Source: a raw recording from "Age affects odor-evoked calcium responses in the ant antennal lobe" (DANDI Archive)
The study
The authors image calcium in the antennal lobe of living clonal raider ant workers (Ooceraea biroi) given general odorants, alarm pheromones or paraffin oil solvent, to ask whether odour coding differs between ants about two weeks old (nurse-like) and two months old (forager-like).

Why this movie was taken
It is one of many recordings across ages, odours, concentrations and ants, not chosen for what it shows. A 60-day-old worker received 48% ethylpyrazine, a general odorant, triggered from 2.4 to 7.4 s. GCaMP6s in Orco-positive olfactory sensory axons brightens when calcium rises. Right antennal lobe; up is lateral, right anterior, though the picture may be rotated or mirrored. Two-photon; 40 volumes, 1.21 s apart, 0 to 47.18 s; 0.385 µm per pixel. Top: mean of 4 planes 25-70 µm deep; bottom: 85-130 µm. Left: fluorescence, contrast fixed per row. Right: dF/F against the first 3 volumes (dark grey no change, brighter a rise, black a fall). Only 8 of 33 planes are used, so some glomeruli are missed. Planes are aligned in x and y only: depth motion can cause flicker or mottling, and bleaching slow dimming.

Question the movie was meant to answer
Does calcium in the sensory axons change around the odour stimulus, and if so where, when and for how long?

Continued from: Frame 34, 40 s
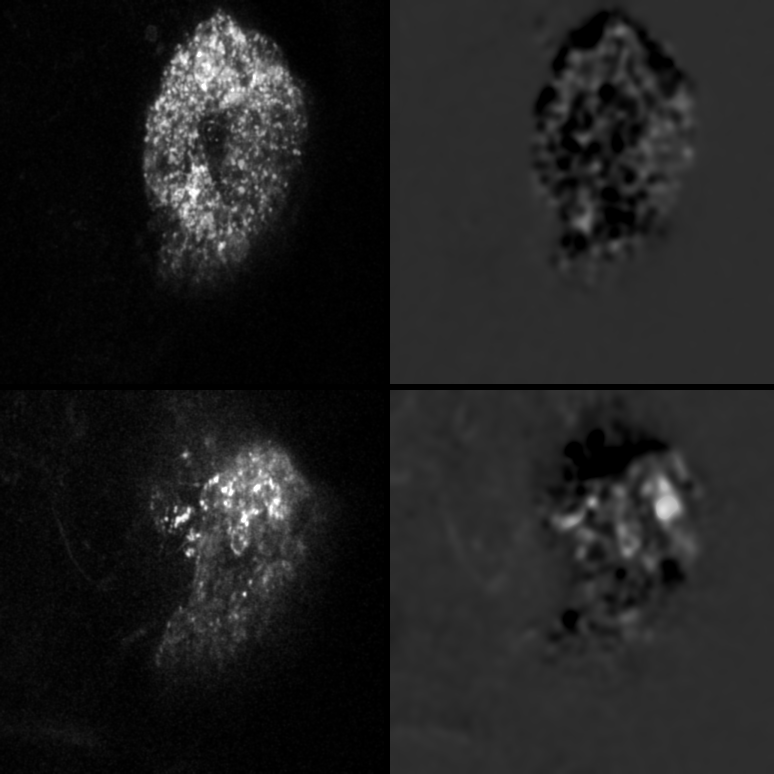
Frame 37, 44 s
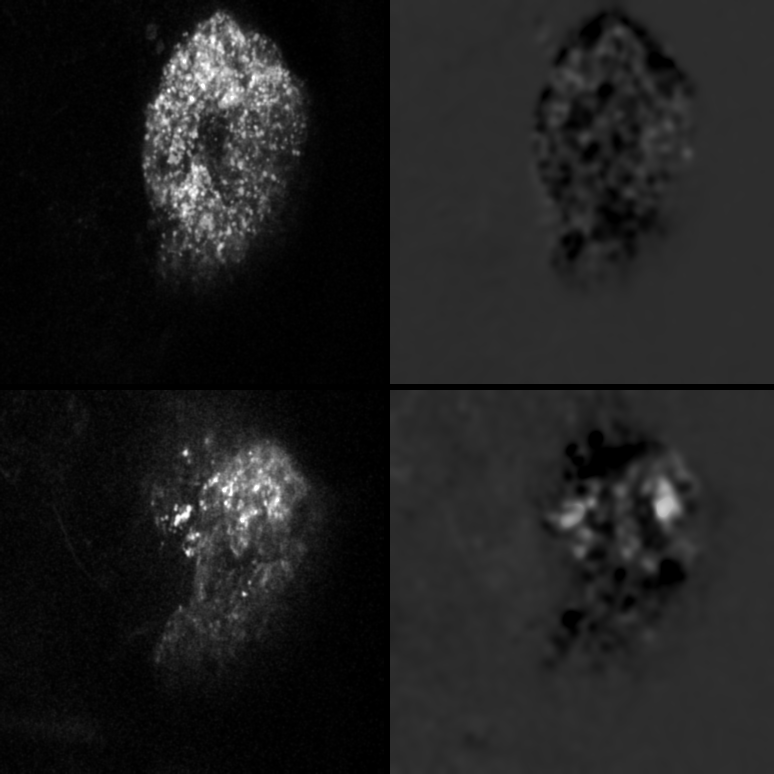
Calcium in the deep anterior terminals may be starting to recover about 36 s after the valve closed, but the brain is also moving partly back, so the slight dimming cannot be assigned to either. The patch keeps its place and tapers laterally again, while its brightest core shrinks a little by 44 s. Over the same step the shallow lobe's gains and losses soften and its lateral-rim deficits shrink, as expected if axons return closer to their baseline depth. The patch survives this partial return, which argues against displacement as its only cause, but many deep lateral axon profiles are still missing.

The elongated spot near the shallow medial end, present since about 22 s, disappears as the tissue moves, supporting displacement over spontaneous firing there. The posterior deep puncta do the opposite and stay bright while the tissue moves back, so ongoing firing is at least as likely as movement for them. The deep medial neuropil sinks further below baseline, and no other sampled glomerulus is clearly recruited.

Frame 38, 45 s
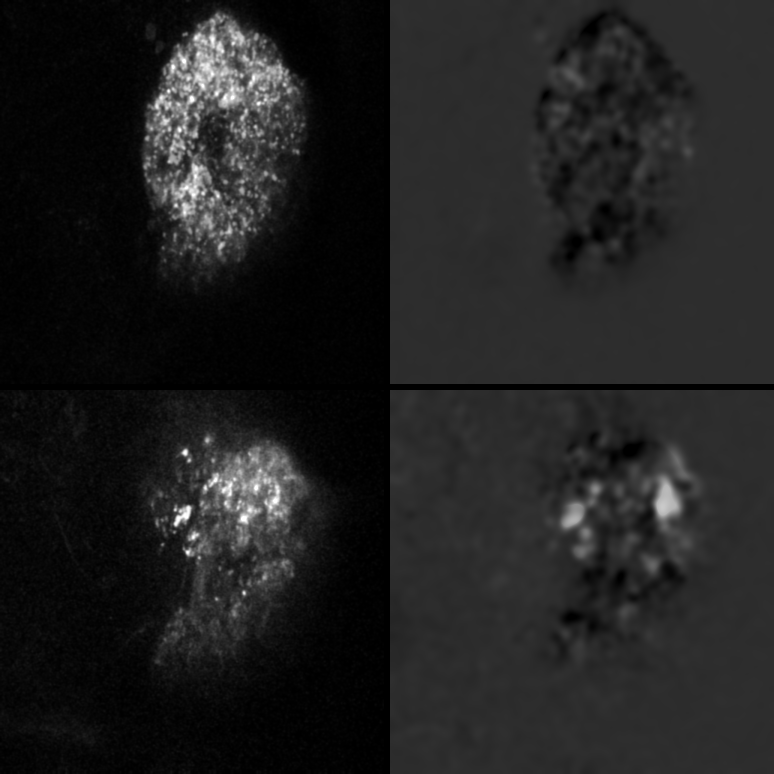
Calcium in the deep anterior terminals probably remains above baseline about 38 s after the valve closed, because their patch survives the brain's clearest return toward its starting depth. Many deep lateral axon profiles missing since 18 s reappear in a single volume, and losses in the lateral and medial deep neuropil shrink. If displacement alone had held the patch bright, this return should have dimmed it; instead it broadens and brightens slightly. That small gain came with the movement and need not mean more calcium. It makes up only part of the dimming since 40 s, so a slow recovery remains possible.

The return is incomplete: a faint streak appears at the lobe's rim beside the patch, and the shallow medial end stays below baseline. The posterior puncta brighten further, to about 60% above baseline, in a tighter group, as the tissue around them comes back toward its starting depth. That makes spontaneous firing there more plausible than displacement, though their late onset still argues against an odour response.

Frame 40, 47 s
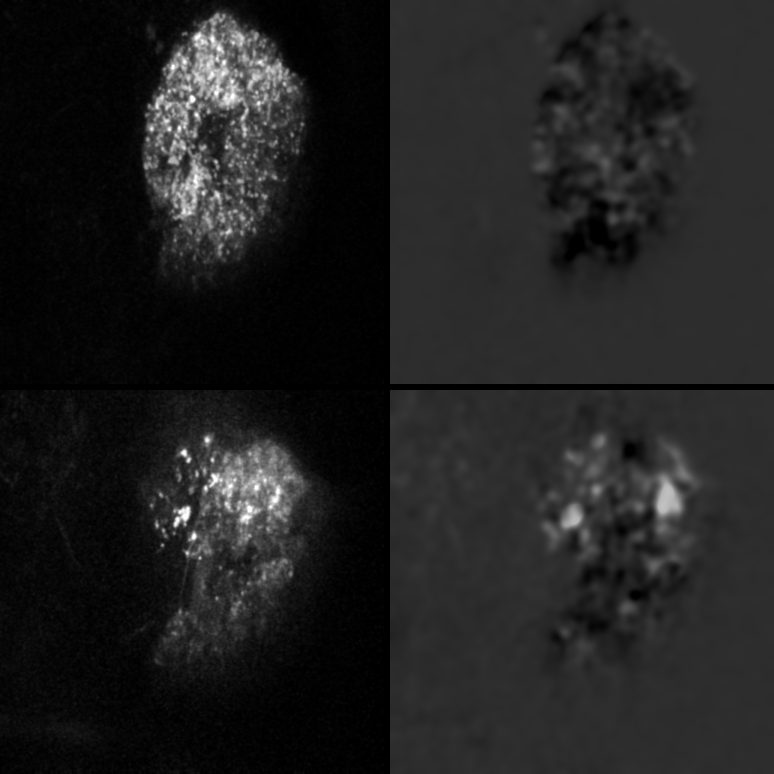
The brain shifts in depth once more as the recording ends, while calcium in the deep anterior terminals probably remains above baseline almost 40 s after the valve closed. Little changes at 46 s. At 47 s the deep lateral axon profiles sharpen and rise above baseline, thin fibres reappear below them, and the shallow medial end dims. The same signs marked the 2 s shift, so the tissue is probably near that depth again; yet the anterior patch, absent then, keeps its place at about 70% above baseline. This favours calcium over displacement alone, although the rim streak beside it persists and the depths need not match exactly.

The posterior puncta pass the same test. They are about two-thirds brighter than at 2 s, while neighbouring deep terminals are back within about a tenth of their 2 s brightness, so calcium probably rose late in these axons too, perhaps by spontaneous firing.

Ethylpyrazine therefore probably recruited one small group of sampled terminals, from about 6 s, rising steeply to 8 s and more slowly until about 11 s. Only a partial dimming from the later peak is seen, and movement may account for it, so the response's duration, and whether odour lingered, remain unknown.

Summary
In the ant antennal lobe, axons of Orco-positive sensory neurons end in glomeruli, where odour-driven spiking brings in calcium, reported by GCaMP6s, and triggers transmitter release. In other insects, axons sharing a receptor converge on one glomerulus.

The axons showed no clear odour response through 5 s. The brain shifted in depth at 2 s and moved back through its starting position at 5 s, redrawing axon profiles in ways calcium cannot. From about 6 s, a compact group of terminals at the deep lobe's anterior edge brightened, steeply to 8 s (about 60% above baseline) and slowly until about 11 s, after the valve closed at 7.4 s. It reached 90 to 100% at times between 22 and 36 s, while the brain was displaced, and was still about 70% above baseline at 47 s. Many deep lateral axon profiles were missing from 18 to 44 s but reappeared at 45 s, and by 47 s the tissue looked close to its 2 s state. The patch survived that return, so calcium in these terminals very probably did rise. A posterior group of axon puncta brightened only from 36 s. The shallow lobe showed mainly motion-related gains and losses.

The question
Partly answered. Calcium very probably rose in one small group of deep anterior terminals, one or two glomeruli in size, beginning about 3.6 s after the trigger. The best evidence against displacement is that the patch is bright at 7 to 8 s and at 47 s, when the deep tissue lies close to depths at which it was absent between 1 and 4 s. Other recordings agree. Two other old workers given ethylpyrazine each show one compact deep patch that starts between 6 and 8.5 s and stays well above baseline to the end. Another ethylpyrazine trial in this ant shows a weaker rise, about 25%, in the matching terminals. Given 4-methyl-3-heptanone, the same ant responds most strongly in a different deep glomerulus. Duration is unanswered, because no full recovery is seen and movement may support part of the plateau. Weak responses elsewhere could be hidden by movement or lie in unsampled planes. No solvent recording was compared, so odour specificity is suggested rather than proven.

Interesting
1. The anterior terminals stay bright almost 40 s after the valve closes, longer than GCaMP6s should allow, since it decays at about 1 to 5 per second (PMC5138832). Odorant may linger on the antenna, or the neurons may keep firing. The long plateau in two other ants makes movement a less likely cause, but the weaker rise in this ant's other trial fades within about 30 s. Measuring odour clearance, testing lower concentrations and recording sensilla with a motion-insensitive reference dye in the brain would separate these.

2. Axon puncta at the deep lobe's posterior edge brighten from about 36 s and at 47 s are about two-thirds brighter than at 2 s, although the tissue is near the same depth. They probably fire spontaneously, with displacement a weaker alternative; my confidence is moderate. Developing sensory neurons of this species do show spontaneous calcium transients (PMC13733831), but that is pupal. Long odour-free recordings of full volumes would show whether adult axons fluctuate like this.

3. The brain shifts at 5 s, while odour is on, and tissue outside the lobe comes into view. The ant could be reacting through muscle contraction. Confidence in a link is low, since shifts also occur at 2 s and long after odour. Filming the ant's muscles or antennae across repeated odour and solvent trials would test it.

